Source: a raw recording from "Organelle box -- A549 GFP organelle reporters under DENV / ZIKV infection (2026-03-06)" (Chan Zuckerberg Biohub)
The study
Live A549 human lung adenocarcinoma cells, each well carrying one GFP-tagged organelle marker, were imaged in 3D every 6 hours on a spinning-disk confocal, in two uninfected wells, a Dengue-virus well and a Zika-virus well. The archive gives no virus dose.

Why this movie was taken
It is one field of uninfected well A1, a control for the infected wells; 18 uninfected, 9 Dengue and 8 Zika fields were filmed with this marker. Left: GFP-tagged MAP4, a marker for microtubules, as the archive's maximum projection, which may not span the whole cell depth; gamma 0.7, fixed contrast, brightest parts can saturate. Right: label-free phase, one plane, reconstructed from brightfield. 0.353 µm per pixel. Only 4 frames, at 0, 6, 12 and 18 h after the first; filming began a few hours after virus was added to the infected wells. Cells can move, divide or detach unseen between frames. No channel reports infection or shows nuclei, and bleaching, drift and focus are uncorrected. Fields of one well may overlap and are not independent replicates. Nobody chose this field for what it shows.

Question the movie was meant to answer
What do the MAP4 signal, cell shape and cell number look like over 18 h without virus, for comparison with infected wells?

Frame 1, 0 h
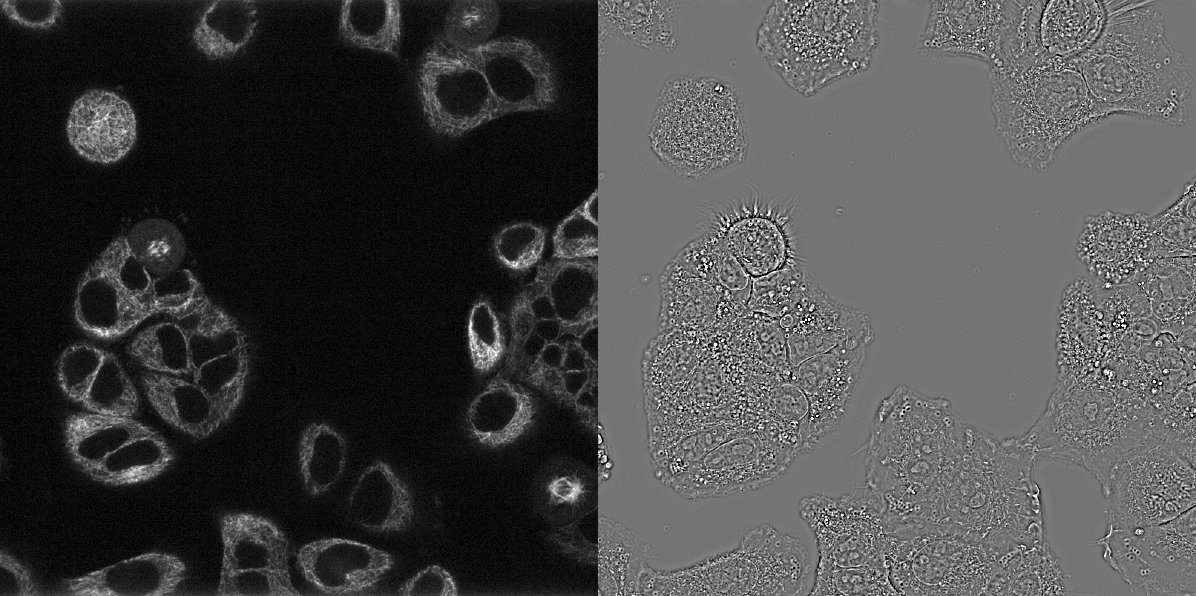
These A549 cells are epithelial-like tumour cells that grow in adherent islands and divide in culture. Their microtubules carry organelles, position the nucleus and are rebuilt into a spindle at each division. MAP4 binds along microtubules and stabilises them, so its GFP tag reports the polymer plus any unbound MAP4. Flaviviruses are known from other work to remodel the perinuclear cytoplasm; this uninfected field shows what growth and time alone do.

At the start the population is attached and proliferating, with cells covering a little under 60% of the field. In most cells MAP4 marks a dense interphase mesh that wraps the nucleus, leaving it as a dark void. Phase shows cell margins reaching well beyond this mesh, probably because the projection misses thin lamellae, so MAP4 outlines understate spreading. One isolated disc has mesh across its whole area, probably microtubules lying over or under the nucleus, so neither channel shows whether it holds one nucleus or two.

Three cells are in mitosis: one atop the left island, one near the upper right and one at the lower right. The first two have a compact central spindle in a dim, even cytoplasm, consistent with disassembly of the interphase array; both have rounded up, with retraction fibres still tethering them to the substrate. The third has astral microtubules around a hollow spindle while its body is still flat and broad, so it is probably in prometaphase and has not rounded. Paired voids in neighbouring cells could be recent sisters or binucleate cells; one frame cannot tell.

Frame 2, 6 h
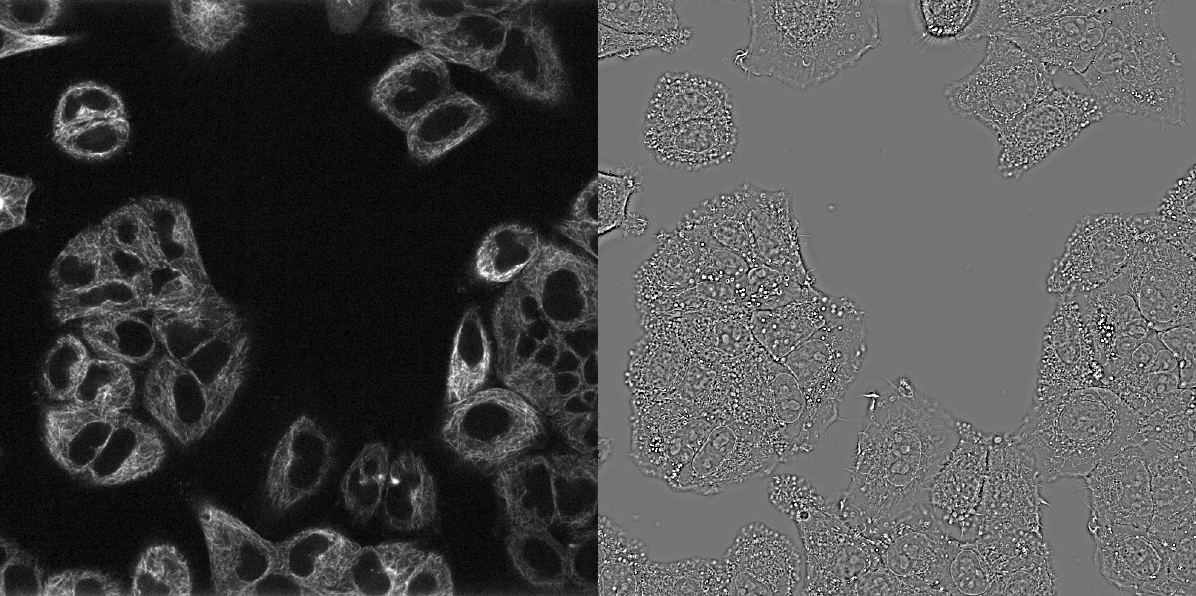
The uninfected cells are passing through mitosis and rebuilding interphase arrays. None of the three earlier mitotic cells still carries a spindle. Where the lower-right spindle stood, two spread cells share a border, each with MAP4 mesh around its nuclear void, so they are probably its daughters. Four interphase cells now lie where the upper-right spindle and two spread cells were, as one division would give. The isolated disc now shows two adjoining cells, with a matching boundary in phase. It may have divided, but the pair may have been hidden under the mesh at 0 h: a spread cell at the top edge loses its void behind mesh now without dividing, so void visibility depends on what depth was imaged.

In the lower centre, a single cell has been replaced by a pair with MAP4-bright spots flanking their shared border, about 5 µm apart. These are probably the microtubule bundles of a midbody, meaning that division is recent and the final cut may be unfinished. A rounded cell at the top edge has dim, even MAP4 and retraction fibres, so it is probably entering or in mitosis.

The right-hand island's cluster of small voids persists. In phase several have a smooth envelope and nucleolus-like bodies, so they are more likely nuclear lobes or multiple small nuclei than vacuoles; they arise here without virus. Elsewhere the interphase mesh stays dense, with no general loss, while cell cover rises to about 65%.

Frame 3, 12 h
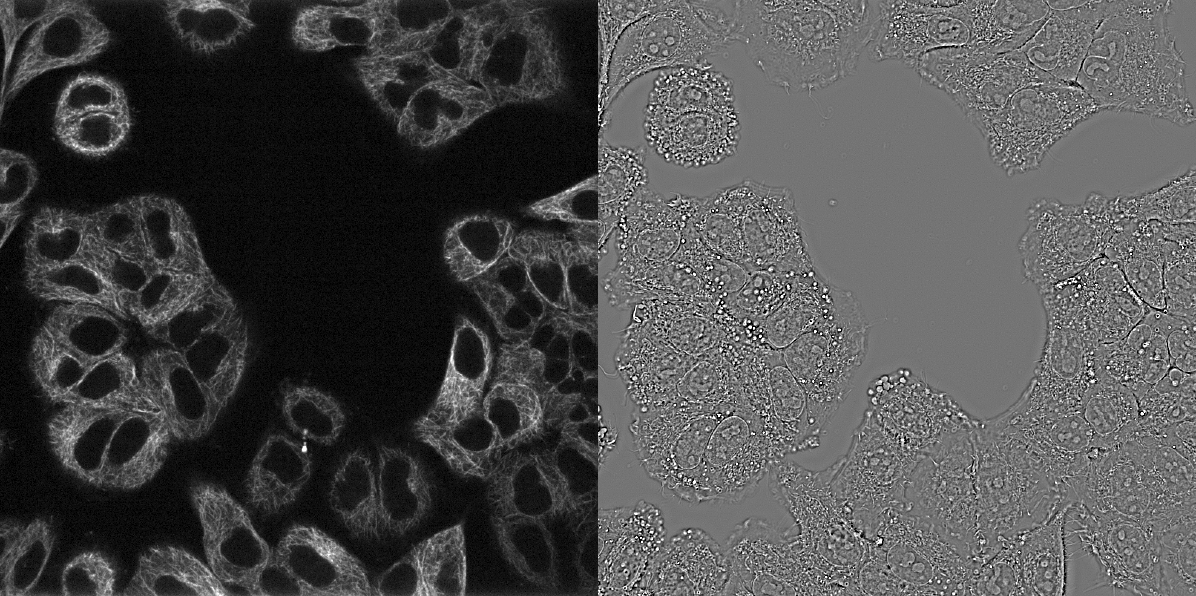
The uninfected population is still dividing, and its daughters return to interphase within one frame interval. The lone lower-centre cell has become two, each with MAP4 mesh around its own nuclear void. Bright MAP4 spots lie in line between them, probably the dense microtubule bundles of a midbody, so the final cut may not be complete. The neighbouring pair that had such spots at 6 h has lost them and spread its mesh, which supports the midbody reading and suggests those bundles have been dismantled; in HeLa cells this microtubule cut precedes the membrane cut (PMC10908825).

At the right island's free edge, two smaller cells now occupy the place of one large cell, so it probably divided unseen. Deeper in that island, two cells with a sharp common border replace one with a large nucleus; their two nuclear voids together match the old one in area, which suggests another division, though one could have come in from beyond the field. The clustered small voids are still present there. The rounded top-edge cell is gone and spread cells occupy its place, though its fate cannot be traced.

The left island rearranges and extends outward without a clear division. The isolated pair stays compact and joined, but in phase the thin margins of neighbours now reach it. Cells cover about 75% of the field. No cell is clearly in mitotic rounding now, but interphase mesh persists throughout.

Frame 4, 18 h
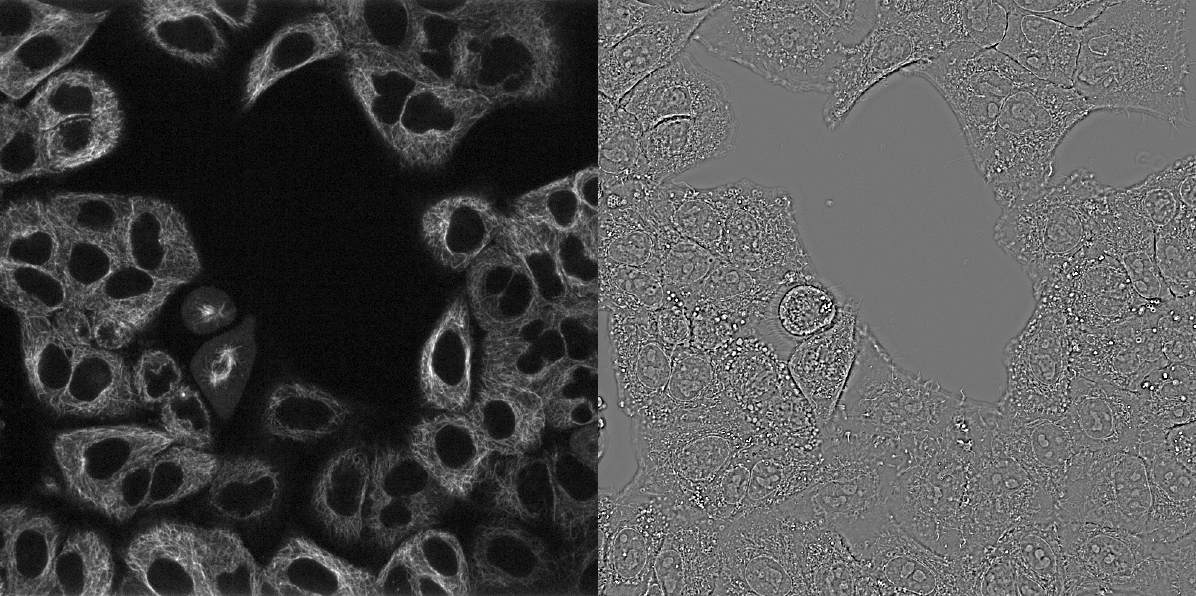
Mitosis is again caught in the uninfected population: two neighbours at the left island's free edge have replaced their interphase mesh with spindles. Their dim, even cytoplasm probably holds MAP4 released as the old arrays came apart; in other cells, mitotic phosphorylation weakens MAP4's grip on microtubules (PMC7479186). One has rounded up around a compact, perhaps tilted spindle. The other stays angular although two asters flank a hollow spindle, probably in prometaphase around chromosomes, much like the flat lower-right cell at 0 h. They may be the sister-like pair seen there at 12 h, cycling nearly together. A third cell, cut by the right edge, has the same dim, even MAP4 and no mesh, and is probably mitotic too.

Beside the spindles, two small cells with rebuilt mesh and irregular nuclear voids share a bright MAP4 spot, probably a midbody. Another small pair lies within the island, and the island's lower pair of nuclei has become three, two of them smaller than before, so two or three divisions probably occurred unseen. The lower-centre pair has lost its bridge and separated, consistent with completed abscission.

The formerly compact isolated pair has flattened and broadened its contacts, after neighbours' margins had already reached it at 12 h. Cells now cover about 82% of the field as spreading margins narrow the cell-free gap. Interphase mesh shows no general collapse: its average brightness has changed by only about 4% over 18 h without virus.

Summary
A549 cells grow as adherent islands, and each cell cycles between an interphase microtubule mesh around the nucleus and a mitotic spindle. MAP4 follows both states. At 0 h three cells have spindles: two are rounded and tethered by retraction fibres, and one is still flat. By 6 h probable daughters occupy the lower-right spindle's place and a lower-centre pair carries probable midbody spots. At 12 h no cell is clearly mitotic, but a probable midbody joins a second lower-centre pair and new pairs stand in the right island. At 18 h that bridge is gone, two left-island neighbours have spindles, a third cell at the field edge is probably mitotic, and small daughters sit nearby. Mitosis thus turns the array over in one cell at a time, while neighbours keep theirs and maintain spreading and contact. Division, spreading and entry from outside together raise cell cover steadily, from about 58% of the field to 65, 75 and 82%.

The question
This movie answers partly. Without virus, MAP4 stays a filamentous perinuclear mesh in interphase cells at all four times, with average mesh brightness steady to about 5%, and gives way to an even haze, usually with a visible spindle, only in mitotic or probably mitotic cells (0, 6 and 18 h). Most cells remain flat and joined in islands; rounding is occasional and, where its place can be followed, reverses. Cell number rises, with divisions inferred at 6, 12 and 18 h, though border crossing and lobed nuclei prevent an exact growth rate. No death is evident, but loss between frames cannot be excluded. One other field of this well and one of the second uninfected well show the same pattern: cover rises from 45 to 64% and from 53 to 86%, with steady mesh. Whether infected cells differ needs those movies, matched for time and density.

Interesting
1. The two spindle-bearing neighbours at 18 h may be sisters cycling nearly together, but they differ in shape: one is round, the other angular despite its asters. A flat cell with a similar hollow spindle at 0 h suggests that some A549 cells assemble spindles before they round. In other cells, rounding needs focal adhesions to be dismantled at mitotic entry (PMC9106588), so the angular cell may be earlier in mitosis or still held by adhesions. Confidence is moderate for stage, low for kinship. Imaging every 5–10 minutes with chromatin and adhesion markers would test both.

2. The isolated pair is compact at 6 and 12 h, then flattened at 18 h. Neighbours' thin margins already reach it at 12 h, so contact came before flattening and may have promoted it, though growth or time alone could also explain the change. Confidence in the order is moderate, in the cause low. Plating pairs on micropatterns with and without neighbours would separate these.

3. Clustered small voids exclude MAP4 in the right island at all four times, although they look larger and more joined at 18 h. Smooth envelopes and nucleolus-like bodies in phase make nuclear lobes or multiple small nuclei more likely than vacuoles (moderate confidence). They occur without virus, so similar voids in infected wells need caution. DNA and lysosome or membrane dyes would identify them.

